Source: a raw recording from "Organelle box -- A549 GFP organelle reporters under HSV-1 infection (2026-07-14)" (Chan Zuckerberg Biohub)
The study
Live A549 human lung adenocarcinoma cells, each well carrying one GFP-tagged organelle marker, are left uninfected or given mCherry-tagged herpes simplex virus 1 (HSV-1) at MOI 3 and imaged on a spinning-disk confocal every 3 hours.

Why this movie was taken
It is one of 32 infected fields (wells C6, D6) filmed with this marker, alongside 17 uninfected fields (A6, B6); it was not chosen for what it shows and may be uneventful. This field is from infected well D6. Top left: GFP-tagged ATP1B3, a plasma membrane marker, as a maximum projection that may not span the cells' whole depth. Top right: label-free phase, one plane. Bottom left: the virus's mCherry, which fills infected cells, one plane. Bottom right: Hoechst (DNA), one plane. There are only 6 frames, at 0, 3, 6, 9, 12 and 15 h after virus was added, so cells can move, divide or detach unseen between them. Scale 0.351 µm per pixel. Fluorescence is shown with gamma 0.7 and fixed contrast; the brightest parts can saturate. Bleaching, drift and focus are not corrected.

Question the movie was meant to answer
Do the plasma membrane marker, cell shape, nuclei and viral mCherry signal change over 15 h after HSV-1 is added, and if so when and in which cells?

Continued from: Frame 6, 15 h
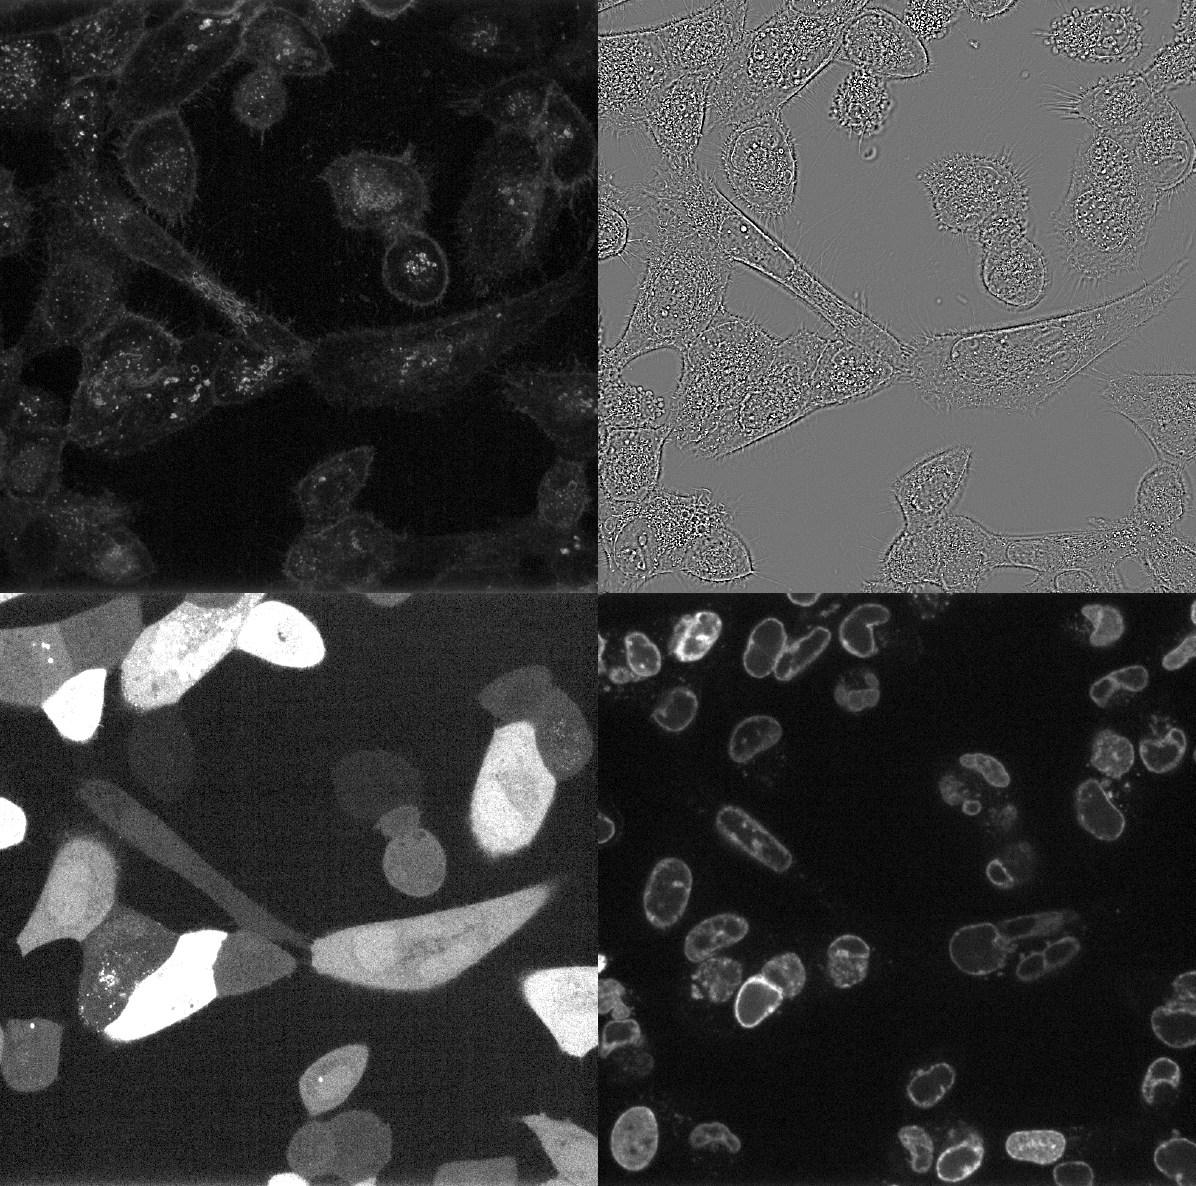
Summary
ATP1B3 helps deliver Na⁺/K⁺-ATPase to the plasma membrane; viral mCherry reports which A549 cells are expressing the HSV-1 genome. At 0 and 3 h the cells form a mostly continuous, migrating sheet with ATP1B3 at contacts and in puncta, and no detectable mCherry. Expression appears in about four cells at 6 h, about eleven at 9 h and about twenty (half the cell area) at 12 h, and reaches most cells by 15 h. The earliest become the brightest, as expected from staggered onset followed by accumulation. Nuclei in positive cells increasingly show a thin Hoechst rim around a dark interior, probably host chromatin displaced by viral replication compartments. From 6 h the sheet breaks into islands, and cells become oval, spindle-shaped or stretched, trailing retraction fibres. ATP1B3 dims but stays in outlines; tubules appear in the brightest cell at 9 h, and from 12 h bright perinuclear puncta and tubules mark several positive cells, suggesting retention in endosomal or Golgi membranes. Cells probably fuse between 9 and 12 h and again by 15 h.

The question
Largely answered. All four features change. mCherry is absent at 0 and 3 h, present from 6 h and widespread at 15 h. Hoechst rims are tentative at 3 h but match mCherry-positive cells well from 9 h; they also occur in some dark cells from 6 h, whereas in two uninfected fields they are rare through 15 h. Shape changes from 6 h, strongly at 9–15 h, including in mCherry-dark cells; several of these later turn positive, but one rounded cell at 15 h is still dark. Cell-free area grows from about 13% to 29%, and two other infected fields also open, while the two uninfected sheets close their gaps by 12 h. ATP1B3 within cells falls by about 73% in 15 h, against 26–30% in the uninfected fields, so bleaching explains only a minor part. Opening and dimming therefore go with infection, though cell thickness, internalisation and lower synthesis cannot be separated, and only a few fields were compared.

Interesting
First, a round expresser and a dark neighbour become one body at 12 h, which takes in a spindle-shaped cell by 15 h and then holds all three sets of nuclei. A second pair beside the brightest cell loses its ATP1B3 border by 15 h. Other touching cells keep sharp mCherry borders, so fusion may be restricted to certain pairs. Fairly confident for the first, moderate for the second; faster imaging, a membrane dye, or gB-null virus would test it.

Second, one cell has bright mCherry foci within the outlines of both its rimmed nuclei at 12 h, before its signal partly saturates at 15 h. The reporter may gather in nuclear compartments, or in vesicles above the nucleus. Low to moderate confidence; z-stacks with ICP8 and lamin staining would distinguish these.

Third, several cells retract before mCherry is detectable and turn positive later. Since uninfected sheets do not retract, early viral effects that precede visible reporter, or signals and lost contacts from infected neighbours, are likelier than general culture stress. Good confidence in the order, low in the mechanism; ICP4 staining and UV-inactivated virus would help.

